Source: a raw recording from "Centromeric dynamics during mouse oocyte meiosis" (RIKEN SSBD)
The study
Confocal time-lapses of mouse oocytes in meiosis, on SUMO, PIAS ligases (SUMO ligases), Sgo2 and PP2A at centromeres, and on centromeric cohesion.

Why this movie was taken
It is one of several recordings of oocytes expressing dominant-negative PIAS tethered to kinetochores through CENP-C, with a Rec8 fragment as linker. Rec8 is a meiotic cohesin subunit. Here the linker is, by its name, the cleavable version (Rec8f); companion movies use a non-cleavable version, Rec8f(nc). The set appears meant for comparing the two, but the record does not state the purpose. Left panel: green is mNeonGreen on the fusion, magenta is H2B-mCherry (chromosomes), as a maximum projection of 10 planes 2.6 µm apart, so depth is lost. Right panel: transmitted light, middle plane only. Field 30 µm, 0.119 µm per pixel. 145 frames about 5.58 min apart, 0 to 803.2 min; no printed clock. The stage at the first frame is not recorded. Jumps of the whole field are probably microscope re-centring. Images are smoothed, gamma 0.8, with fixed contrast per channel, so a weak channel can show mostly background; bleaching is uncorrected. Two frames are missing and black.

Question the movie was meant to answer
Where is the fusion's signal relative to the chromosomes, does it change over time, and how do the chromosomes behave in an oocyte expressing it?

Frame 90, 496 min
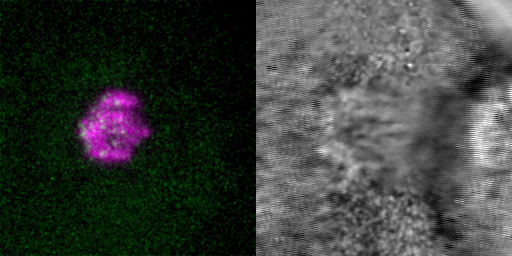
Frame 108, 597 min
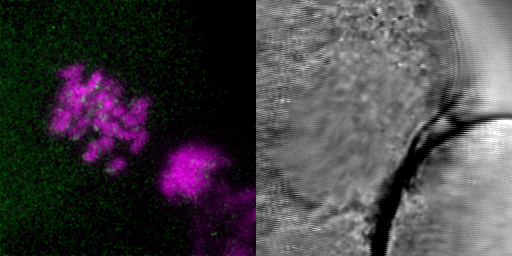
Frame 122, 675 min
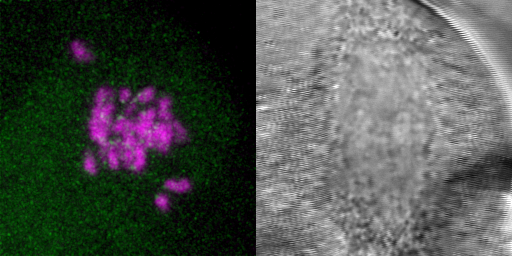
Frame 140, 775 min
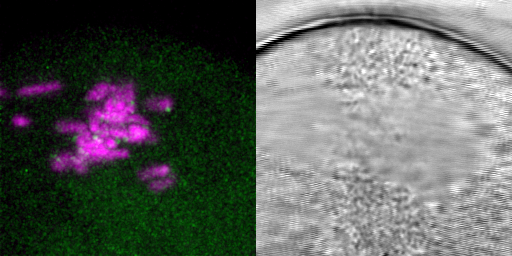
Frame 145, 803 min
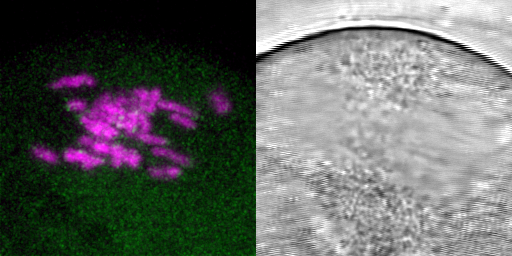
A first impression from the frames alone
Meiosis II chromosomes never align: small rods keep leaving and rejoining the core. Seen: from about 619 min, small bodies detach on both poleward sides, return and are replaced by others, with no plate by 803 min. My notes put each isolated body near 3% of retained H2B signal, against 2.5% for an average chromatid and 5% for a dyad. Known: single chromatids cannot bi-orient stably, while dyads with attachment errors can also oscillate. Inference: sister chromatids separated early in this oocyte, although cleavable-linker companions end compact.

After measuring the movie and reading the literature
Small chromosome bodies wander in one meiosis II oocyte
In one mouse oocyte the chromosomes never formed a plate during the five and a half hours filmed after its first division: small bodies were seen apart from the main group in all 38 usable frames examined, probably because some paired chromosome copies had come apart too early, though this was not tested directly.

The decisive tests come first because they are missing: no chromosome spread, centromere count, cohesin staining or 3D H2B measurement is available. The sister-separation reading below is therefore an inference from one oocyte.

After anaphase I a mouse oocyte should line up 20 dyads, each two joined sister chromatids; congression normally takes about 70 min (PMC6680117). This oocyte did not do so. The set retained in the oocyte had at least one body apart from the main group in 38 of 38 frames, 128-334 min after anaphase. Bodies averaged 2.2, then 4.6 per frame, lay on opposite sides, and the spread grew. At 260-340 min the comparable companions had 0.08-1.08. L53 also scattered in early prometaphase II but gathered. None of the five other dividing oocytes showed the persistent scatter. Projection cannot invent it. Whether the same bodies leave and return could not be followed.

Body size favours chromatids without proving it. The median share of H2B was 3.0% in 114 body-frames, against 4.8% in L52 and 6.2% in L53, and the gap held at three thresholds. Non-cleavable strays were also near 3%. Several results go the other way. The bodies are dim relative to the core (0.67 against 0.92-0.96 in cleavable companions), so sparse planes may lose signal, although bright bodies alone still give 3.2% against 5.5-6.2%. Twelve of 114 are dyad-sized, and 16 of 69 with visible green have two or more spots. The summed shares are close to those of the smallest dyads. Clear spots sat at an end in 40 of 47 rods, but 13 of these were at the inner end. I put separation of at least some sisters at 65% and misattached small dyads at 20%.

The behaviour has precedent. In the nearest paper opened, chromatids produced by cutting Rec8 move from one spindle end to the other (PMC3898714), and single sisters are said not to align in meiosis II (PMC5612927). The probable source, Ding and colleagues 2018, is cited for a role of SUMO and PIAS in cohesion after anaphase I (PMC12436617), but I could not read it.

What remains is the group: 1 of 4 oocytes labelled cleavable behaved this way. Its centromeric green fell across anaphase I like cleavable L53 (0.71 and 0.69), but later was no lower than in one non-cleavable movie. Incomplete rescue, damage and ordinary variation are all untested.

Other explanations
Intact but misattached dyads, with the smallest preferentially displaced: about 20%. For: summed shares are near the smallest-dyad sum; 16 of 69 bodies have two or more spots; some rods exceed 4.5 µm. Against: median share below companion isolated bodies at three thresholds, up to 7 bodies at once.

Mixture of chromatids and dyads: counted within the favoured reading, which requires only some separation.

Delayed prometaphase II: about 8%. For: wild-type chromosomes travel up to 15 µm in this stage, and L53 scatters early. Against: spread increases between 130 and 334 min.

Sick or light-damaged oocyte, or abnormal exit toward anaphase II: about 6%. For: rods lengthen late; a different frame interval suggests a different session. Against: a spindle zone is present throughout and H2B does not fall.

Projection, threshold or polar-body artefact producing the scatter: about 1%. It could distort size (planes 2.6 µm apart, overlap in the core) but not place bodies in 38 of 38 frames.

Failed linker cleavage as cause: cannot tell. Green spot excess after/before anaphase I: main 0.71, L53 0.69, L16 1.41, presumed L20 0.93; at 200-300 min main 0.56, L53 0.36, L52 0.35, L16 0.77, presumed L20 0.57 (ratios). The early drop argues against full retention; the later level does not separate the groups.

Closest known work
PMC3898714 (opened), nearest: TEV cleavage of Rec8 gives chromatids that move from one end of the spindle to the other. Same: live H2B, failure to align, end-to-end scatter. Differs: meiosis I and zygotes, deliberate cohesin cutting. Left as new: only one oocyte labelled cleavable with similar scatter in meiosis II.
PMC5612927 (opened): Mps1 inhibition gives single sisters after meiosis I in 82% of oocytes; says single sisters cannot align properly in meiosis II. Differs: cause, fixed spreads.
PMC12436617 (opened): persistent separase activity gives single chromatids; cites Ding 2018 for SUMO/PIAS. Differs: cause.
PMC6680117 (opened): normal meiosis II congression; baseline only.
PMC8629431 (opened): centromeric Rec8 cleavage and chromatid formation; different question.
PMC5454377 (search result only): early sister separation in aged oocytes.

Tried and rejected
Sum of shares against the smallest dyads: threshold-dependent. The main movie's own early prometaphase II as dyad reference: bodies merged, 11-15 found. Green spots per body: inconclusive. Green level after anaphase I as cleavage test: early drop cleavable-like, later level between groups. P values of a check: body-frames are not independent, not used as evidence. Scattered chromosomes in L31 frames 66-128: polar body, as the retained plate enters from below at 128-131, so not a repeat. Single-body tracking: unsafe at this interval.

